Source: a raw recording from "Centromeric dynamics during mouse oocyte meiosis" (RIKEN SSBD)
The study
Confocal time-lapses of living mouse oocytes on SUMO, PIAS ligases, Sgo2 and PP2A at centromeres, and on centromeric cohesion.

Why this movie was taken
It is one of eight listed recordings of oocytes expressing a dominant-negative PIAS tethered to kinetochores through CENP-C, four with a cleavable Rec8 fragment as linker and four with a non-cleavable one (both judged from the construct names). This one is the non-cleavable version, mNeonGreen-PIAS(dn)-Rec8f(nc)-CENP-C. Rec8 is the meiotic cohesin subunit cut by separase. Left panel: fluorescence, maximum projection of 10 planes 2.6 µm apart; green is mNeonGreen on the fusion, magenta is H2B-mCherry (chromosomes). Right panel: transmitted light, middle plane only. Field 30 µm, 0.119 µm per pixel; 147 frames about 6.02 min apart, 0 to 879 min. The stage at the first frame is not recorded. Whole-field jumps are probably the microscope re-centring. Images are smoothed (gamma 0.8) with one fixed contrast per channel for this movie, so a weak channel can show mostly background; bleaching is uncorrected, depth is lost in projection, and 2 frames are missing (black).

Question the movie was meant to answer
With this non-cleavable fusion present, how do the chromosomes and the green signal behave over time, and does the oocyte divide?

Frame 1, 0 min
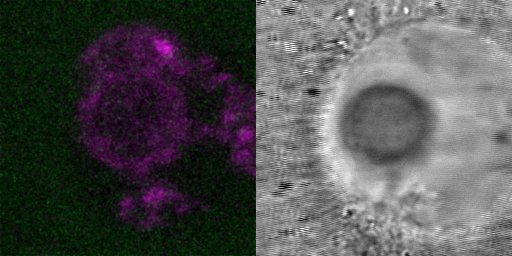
This is a mouse oocyte still arrested in prophase I, with its nucleus, the germinal vesicle, intact. The smooth nucleoplasm is set off from granular cytoplasm, and inside it sits one dense nucleolus about 10 µm across. H2B-mCherry chromatin wraps the nucleolus as a rim, with brighter clumps beside it and elsewhere in the nucleus, some probably pericentromeric heterochromatin. Such a rim is typical of full-grown oocytes competent to resume meiosis, so the chromosomes are not yet condensed into separate bivalents.

Normally, Cdk1 activation breaks down the nuclear envelope, the chromosomes condense, and a spindle aligns the bivalents over several hours. APC/C then releases separase, which cuts Rec8 along the chromosome arms. Homologs part and a small polar body is extruded, while Sgo2–PP2A shields centromeric Rec8 so sister chromatids stay together until meiosis II.

The fusion is meant to place dominant-negative PIAS, which should oppose local SUMO ligation, at kinetochores through CENP-C. Its Rec8 linker should resist separase, so the block should persist through anaphase I. The experiment can show whether chromosomes still align, separate and divide. For now mNeonGreen forms no centromere foci. Its diffuse signal is about a third weaker over the nucleus than over the cytoplasm, so fusion may already be made but kept outside the nucleus, although cytoplasmic autofluorescence could add to that difference.

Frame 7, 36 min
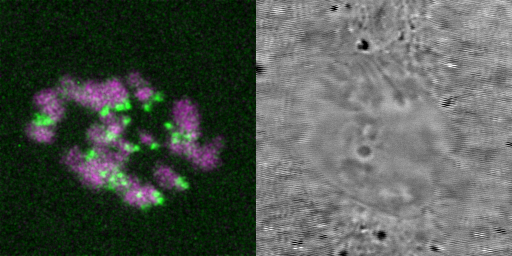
The oocyte has resumed meiosis. The nucleolus is still intact at 6 min, shrunken and irregular by 12 min inside a still visible nuclear boundary, and gone with that boundary by 18 min. This order fits Cdk1 activation, which disassembles nucleoli and then breaks down the envelope. Meanwhile the chromatin collapses off the nucleolus and condenses into thick bodies, probably bivalents, many still touching, that gather into a loose ring about 22 µm across.

mNeonGreen-PIAS(dn) foci first appear at 18 min and brighten through 36 min. Many sit at the tips of chromosome bodies, as expected for kinetochores on telocentric mouse chromosomes, so CENP-C targeting seems to work. The timing suggests that breakdown admits fusion held in the cytoplasm, although Cdk1-enhanced CENP-C binding or continuing synthesis could contribute. Many foci face the ring's interior, perhaps because early microtubules are gathering kinetochores there, but no marker shows them. The fusion has not prevented meiotic resumption or condensation.

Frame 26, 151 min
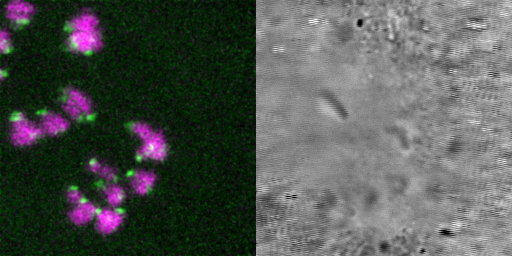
The oocyte is in prometaphase I, about two hours after envelope breakdown, and its bivalents have separated from one another without aligning. The crowded group opens by 54 min and most bodies stand apart by 72 min. They then stay scattered over roughly 30 µm, some beyond the field, so they cannot all be counted. By about this stage, control mouse oocytes usually gather bivalents into a belt around the forming spindle. The spread here looks wide, but one cell without a spindle marker cannot show that the fusion causes it.

H2B-mCherry brightens as the bodies become compact, consistent with continuing condensation. mNeonGreen-PIAS(dn) stays on kinetochores: its foci are brightest around 72–96 min and nearly as bright at 144 min, so the fusion is held there stably, and the smaller number in view mostly reflects bivalents outside the field or overlapping. Many bivalents carry two foci at neighbouring corners, while a few at 72–132 min are drawn into rods with foci at opposite ends. Microtubules are probably pulling those homologous kinetochores apart, but no coordinated alignment or homolog separation follows.

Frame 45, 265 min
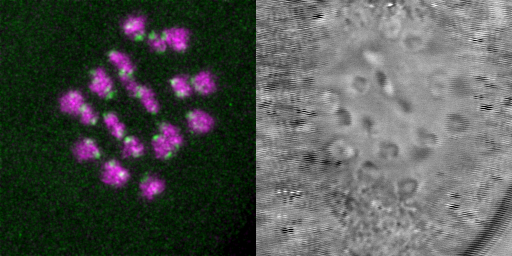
The bivalents have been drawn together, so the earlier scatter was at least partly reversible, although this view shows no narrow metaphase plate. At 169–187 min they are still strewn across the field; by 205 min they crowd into a loose group, and by 265 min roughly 18–19 resolvable bodies occupy about 18 × 22 µm, well separated from one another. That number is close to the 20 bivalents expected, so homologs have probably not parted.

From about 205–223 min several central bivalents lie as nearly parallel rods, many with mNeonGreen-PIAS(dn) foci at opposite ends. This suggests bipolar tension along a shared spindle axis, and the surrounding granule-poor zone fits a spindle excluding organelles. Peripheral bivalents look rounder, either less stretched or seen end-on. Slow alignment is one reading; a tilted belt flattened by projection is another. The kinetochore foci have begun to dim, by roughly a fifth for the brightest, which bleaching or loss of fusion could explain, and no division has begun.

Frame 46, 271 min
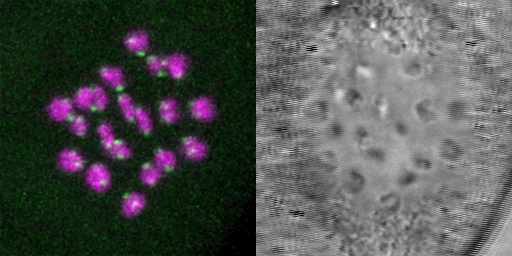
The oocyte is still in metaphase I or late prometaphase I, and its bivalents are held together as one array with homologs still joined. Over these six minutes most bodies keep their neighbours while the group shifts and turns by roughly 10°, and the central parallel rods turn with it. That coordinated movement fits bivalents held in a common spindle, although drift or rolling of the whole oocyte could also produce it, since the granule-poor zone appears to shift as well.

The turn also opens overlapping bodies: a lumpy mass resolves into two, and a faint piece within the central chain shows as a separate rod. About 20 bodies can now be counted, the number expected if every bivalent is intact, so this is better explained by changed overlap than by homologs parting. The array has not narrowed (still about 20 × 22 µm), mNeonGreen-PIAS(dn) remains on many kinetochores, and no anaphase movement or polar body extrusion is visible.

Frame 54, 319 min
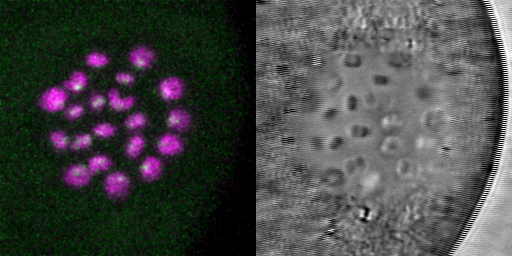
The oocyte still holds all its homologs joined, but the bivalents have drawn into a tighter, more even array, perhaps a metaphase I plate seen nearly along the spindle axis. The array shrinks from about 20 × 22 to 18 × 18 µm, mostly by 301 min, while about 20 bodies remain countable. Two central bivalents are still end-to-end rods with mNeonGreen-PIAS(dn) at their tips at 277 min; by 289 min the rods have shortened, and more foci lie over chromatin than beyond it.

That is what a tilting spindle would produce, with stretched bivalents foreshortened and their kinetochores projected onto them. Lost tension could also shorten rods, and the projection cannot settle it.

The kinetochore signal dims further, partly because it now overlaps chromatin. About five hours after envelope breakdown, no anaphase is visible; control oocytes are often still in metaphase I then, so this is not yet arrest.

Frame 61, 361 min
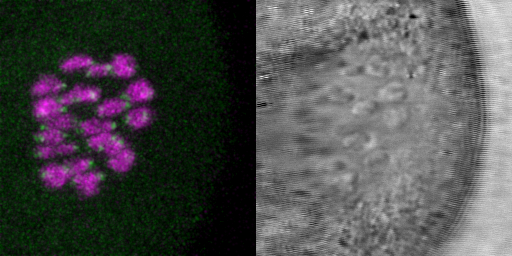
The metaphase I array is turning from a nearly end-on view toward a side view, which shows that its bivalents are still stretched between opposite sides. From 331 min more bodies appear as rods pointing roughly toward the nearby cortex, and by 349–361 min mNeonGreen-PIAS(dn) sits beyond the chromatin, in several rods at both ends. This favours foreshortening over lost tension as the cause of the earlier rounding, and shows that overlap with chromatin explained part of the dimming. The spindle may be rotating, or the whole oocyte rolling.

The array narrows to about 14 µm along the rods but stays about 17 µm across, still too deep for a tight plate seen edge-on; residual tilt or imperfect alignment could explain that. It loosely resembles two groups at 361 min, but many kinetochores still face inward rather than leading outward, and some rods bridge the middle, so this is not anaphase. Its centre remains about 16 µm from the cortex, with no clear migration or polar body.

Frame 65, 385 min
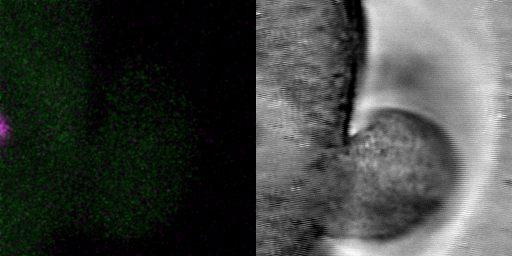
The oocyte has probably begun anaphase I, about six hours after envelope breakdown, so the fusion has not imposed a lasting metaphase arrest. Through 373 min the homologs still look largely joined, but by 379 min many smaller bodies are dispersed over about 19 µm. At roughly 30, they exceed the 20 expected if all bivalents were intact, which suggests that separase has cut arm Rec8 in many. They do not yet form two clear sets, perhaps because the spindle is tilted or segregation is disorderly. Some bodies keep mNeonGreen-PIAS(dn) foci, consistent with a non-cleavable linker, but sister cohesion cannot be judged.

By 385 min the field has jumped, showing a cytoplasmic bulge about 15 µm across, still broadly joined to the oocyte. It could be a nascent polar body pushed out by cortical actomyosin, or a bleb. It contains no visible H2B-mCherry, and the only visible chromatin lies at the field's inner edge, so neither chromosome delivery nor completed division is shown.

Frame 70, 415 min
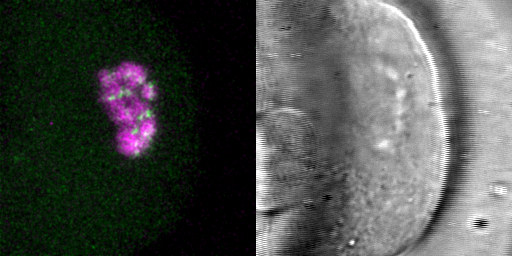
The oocyte now shows a compact, curved band of chromosomes beneath a cell edge, most simply one homolog set after anaphase I. Chromatin is almost out of range from 385 to 397 min, reappears faintly at 403 min and is bright by 409 min; the field and focus probably moved, so the travel itself was missed. The band is about 5 × 11 µm, against 19 µm of scattered bodies at 379 min, and its total H2B-mCherry signal is only a little over half that of the whole array before anaphase, as expected if the other half has left. At 409 min many mNeonGreen-PIAS(dn) foci lie on its side toward the cortex, as expected if kinetochores lead homologs outward; by 415 min it broadens and foci also lie within, perhaps because it tilts.

The partner set is not in view. By 391–397 min a blurred lobe carrying diffuse mNeonGreen reaches about 9 µm beyond the oocyte's dark edge, and at 403 min the chromatin appears in it. So the band lies in cytoplasm pushed out next to the oocyte, probably a large forming polar body. The earlier bulge leaves view by 397 min, so its fate, and whether cytokinesis is complete, are unknown. Fusion still marks kinetochores, as a non-cleavable linker predicts.

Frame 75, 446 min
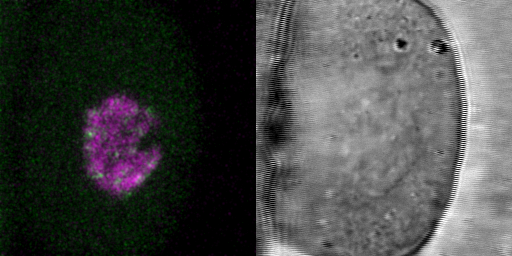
The single homolog set stays clumped after anaphase I and is starting to loosen. By 421 min the band has become an oval sheet with a central gap, about 8.5 × 11 µm, a change fast enough to be mostly a turn toward a face-on view. It then widens slowly to a notched mass about 9 × 12 µm by 446 min. Falling Cdk1 activity probably brought the chromosomes together: in mitotic cells, the surface protein Ki-67 switches at mitotic exit from holding chromosomes apart to letting them cluster (PMC8786303). The lumpy texture of H2B-mCherry hardly changes relative to its brightness, so the chromosomes have not clearly decondensed into a smooth mass.

H2B-mCherry dims by about a quarter from 421 min. mNeonGreen-PIAS(dn) foci, still distinct at 433 min, weaken by 446 min, and the diffuse mNeonGreen around them also falls slightly. Depth or focus can explain a loss shared by both markers, although some fusion may also be leaving kinetochores.

The chromatin-bearing compartment now shows edges on both sides, about 22 µm apart, with small bulges coming and going on the inner one. That outline fits a large polar body beside the oocyte. The other homolog set and completed cytokinesis remain unseen.

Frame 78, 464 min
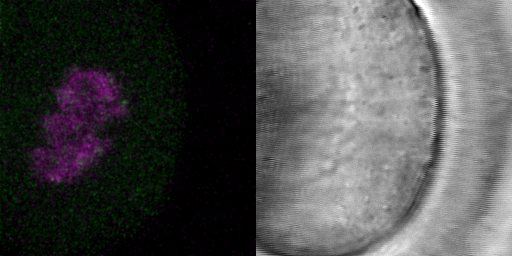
The chromosome set is spreading out, probably the first step in separating its clumped chromosomes again, but none can yet be traced singly. From 446 to 464 min the notched mass becomes a longer, lobed body about 14 µm long, with its texture still lumpy. H2B-mCherry dims steadily, yet the diffuse mNeonGreen of the surrounding cytoplasm dims too and the cell edge changes focus, so much of the fading probably comes from rolling or depth, and decondensation is not shown. No nuclear boundary or nucleolus has appeared, so the cell has not visibly entered interphase.

mNeonGreen-PIAS(dn) foci are scattered across the mass at 452 min, then fade to a few by 464 min, falling roughly in step with H2B-mCherry and the cytoplasm. Depth is therefore the simplest cause, with loss from kinetochores or bleaching possible in addition.

The compartment stays about 22 µm wide until its inner edge passes out of view, and by 458 min its outline curves inward below the chromosomes. It looks like a separate rounded body, consistent with a large polar body. Neither a second homolog set nor completed cytokinesis is visible.

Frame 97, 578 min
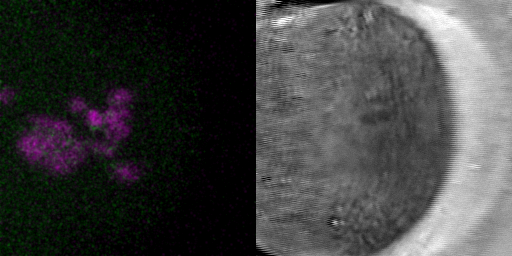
The chromosomes become separate bodies again, then regather without forming a plate, most simply because Cdk1 activity has risen and they have moved into a second meiotic M phase. The mass loosens by 482 min, and by 500–518 min roughly 15–20 H2B-mCherry bodies lie scattered over at least 27 µm, some leaving the field. That is near the 20 dyads of one homolog set, though overlap prevents a firm count. By 542 min they have drawn into two clusters, by 560 min into a bent chain, and at 578 min into a rounded mass about 8 µm across beside smaller lumps. Microtubules probably move them, but no spindle is marked, and rolling or depth also alters the layout.

H2B-mCherry is dimmest around 488–494 min and then partly recovers, so at least some of the fading was optical. The chromosomes probably clumped briefly between the divisions and did not decondense for long. The compartment is now rounded and roughly 30–40 µm across, most like a very large polar body, although a cut near the oocyte's surface is possible.

mNeonGreen-PIAS(dn) foci are lost in background at 482–494 min, but a few stand out again at 518 min and at 566–572 min. Some fusion therefore remains on kinetochores; sister cohesion cannot be judged. No furrow is visible.

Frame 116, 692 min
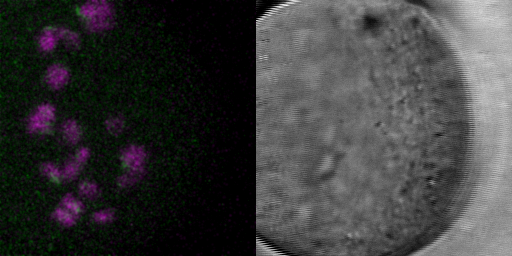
The chromosomes are still in an M-phase state, probably prometaphase II, but they are dispersing instead of forming the tight metaphase II plate usual in control eggs. Through 638 min they remain in loose, shifting clusters. By 656 min they stand apart as compact bodies, which suggests further condensation and loss of clumping, though better focus probably adds sharpness, since both markers brighten together. The group then lengthens from about 17 to at least 27 µm by 692 min, ending as a straggling string of roughly 13–18 resolvable bodies. Poorly organised microtubule pulling could do this, as could a tilting array. No two sets move apart together, so this is not a clear anaphase II. If this compartment is a polar body, the missing plate may reflect its poor spindle and says little about the oocyte's own chromosomes.

mNeonGreen-PIAS(dn) foci are clearer on several bodies from 656 min, so fusion persists on kinetochores. One lobed body has a focus between its lobes at 692 min, perhaps sisters still joined, but size and overlap cannot distinguish dyads from single chromatids. No division is visible.

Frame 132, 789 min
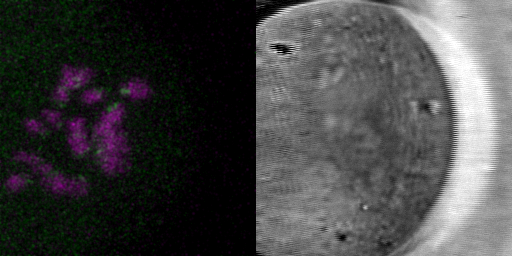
The chromosomes remain in a prometaphase-II-like state, regathering without aligning into a plate. They stay spread over 22–29 µm through 722 min, briefly form a row and a separate cluster at 741 min, join into bent chains by 759–771 min, and occupy about 17 × 15 µm at 789 min. Microtubules that pull on kinetochores without stable bipolar attachment could cause this, although projection and rolling also rearrange them. Because the 741-min groups rejoin, they are not anaphase II.

At 722 min roughly 16–20 bodies are resolvable, near the 20 dyads of one homolog set, though overlap prevents proof. mNeonGreen-PIAS(dn) persists as weak foci at body edges, so some fusion remains on kinetochores.

The compartment's outline curves inward above and below, suggesting a rounded body about 32–36 µm across. Its visible edge is much more tightly curved than the oocyte's was before anaphase. That favours an oversized polar body over a whole oocyte, normally 70–80 µm, unless this plane cuts near the oocyte's surface. No new furrow appears.

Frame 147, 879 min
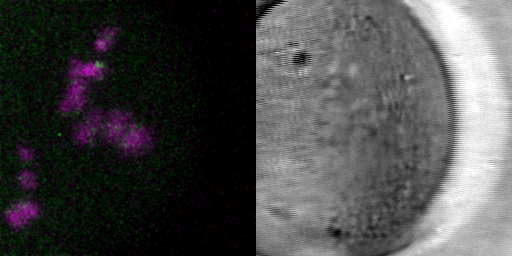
The chromosomes stay in a prometaphase-II-like state to the end of the recording, still without a plate. They gather into a looser-edged clump by 807–819 min, divide into unequal groups at 831 min, and by 849 min form a bent chain with a smaller group beside it. Between 849 and 867 min that group moves about 2–5 µm away while the chain hardly shifts, so whole-cell drift alone cannot explain it. Unequal microtubule pulling could, as could a tilting array. The groups are too uneven, and the chain too continuous, for clear anaphase II.

Only about 10–11 bodies are resolvable at 879 min, probably through overlap, not loss. A few mNeonGreen-PIAS(dn) foci persist, one between two lobes at 849 min, so some fusion remains at kinetochores.

No furrow appears in the rounded compartment. Overall, the non-cleavable fusion allowed meiotic resumption and anaphase I about six hours after envelope breakdown. The chromosomes followed afterwards are most likely one homolog set in an oversized polar body. Their failure to align therefore does not show how the oocyte's own set behaved, and the fusion cannot be blamed for it. The division itself looks real, but the other set and the end of cytokinesis were never in view.

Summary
Meiosis I holds homologs together through arm Rec8, microtubules pull their kinetochores apart, and separase cuts that cohesin at anaphase. This oocyte began in prophase I, then lost its nucleolus and nuclear boundary by 18 min, consistent with Cdk1 activation. mNeonGreen-PIAS(dn) foci appeared then, probably because breakdown let the fusion, until then weaker over the nucleus than over the cytoplasm, reach kinetochores. Bivalents condensed, scattered over about 30 µm by 151 min, and regathered by 265 min. About 20 bodies at 271 min, some stretched with kinetochores at opposite ends, suggest joined homologs under bipolar tension, perhaps in a tilted plate. About 30 bodies at 379 min suggest that anaphase I had begun. A chromatin-free bulge followed at 385 min and a larger cytoplasmic lobe by 397 min. A compact band appeared in that lobe by 409 min with little more than half of the earlier H2B-mCherry signal, so it is probably one homolog set. It stayed clumped, then loosened and dimmed by 464 min. Separate bodies returned by 500–518 min and kept regrouping without a plate to 879 min, resembling prometaphase II. Fusion foci dimmed after about 150 min but persisted.

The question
Largely answered for meiosis I. With the non-cleavable fusion present, bivalents condense, scatter and gather into a metaphase-I-like array (18–361 min), then enter anaphase I (379 min), about six hours after envelope breakdown; a cleavable-linker oocyte parted its homologs at a similar time. The fusion marks kinetochores from 18 min and weakly to the end, as a non-cleavable linker predicts, but dimming cannot be separated from bleaching or depth. The oocyte probably divides: half of the chromatin ends in a rounded compartment about 32–36 µm across beside the oocyte, most likely an oversized polar body. Completed cytokinesis and the oocyte's own set are never seen, so its meiosis II is unanswered here. One oocyte cannot assign any defect to PIAS inhibition.

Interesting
First, chromosomes stay clumped at 409–464 min, then separate by 500–518 min. Cdk1 activity may have dipped between the divisions, letting chromosomes cluster, and oocytes with either linker show the same clump and release. I am fairly sure of the clumping. The dimming is probably largely depth, because cytoplasmic mNeonGreen fades too. A cyclin B1 or Cdk1 reporter with Ki-67, which switches from separating to clustering chromosomes at mitotic exit (PMC8786303), would test the cause.

Second, the chromosome-bearing compartment is unusually large, and the metaphase array was still about 16 µm from the cortex in this plane at 361 min. In mouse oocytes, movement after anaphase onset can make up for a spindle that had not migrated, and oversized polar bodies form when it fails (PMC6168559). One cleavable-linker oocyte also forms a very large polar body, so the non-cleavable linker need not be the cause. Confidence is moderate; whole-oocyte imaging with membrane and tubulin markers would decide.

Third, the later chromosomes repeatedly regroup without a plate. A polar body's poor spindle is the simplest explanation: chromosomes in that large cleavable-linker polar body also splayed apart, while the sets followed in two other non-cleavable oocytes formed plates, with a few small bodies off them. Unstable attachment or lost sister cohesion remains possible. I am fairly sure of the behaviour, not its cause. Tubulin imaging, kinetochore counts in spreads and following both sets would distinguish these.

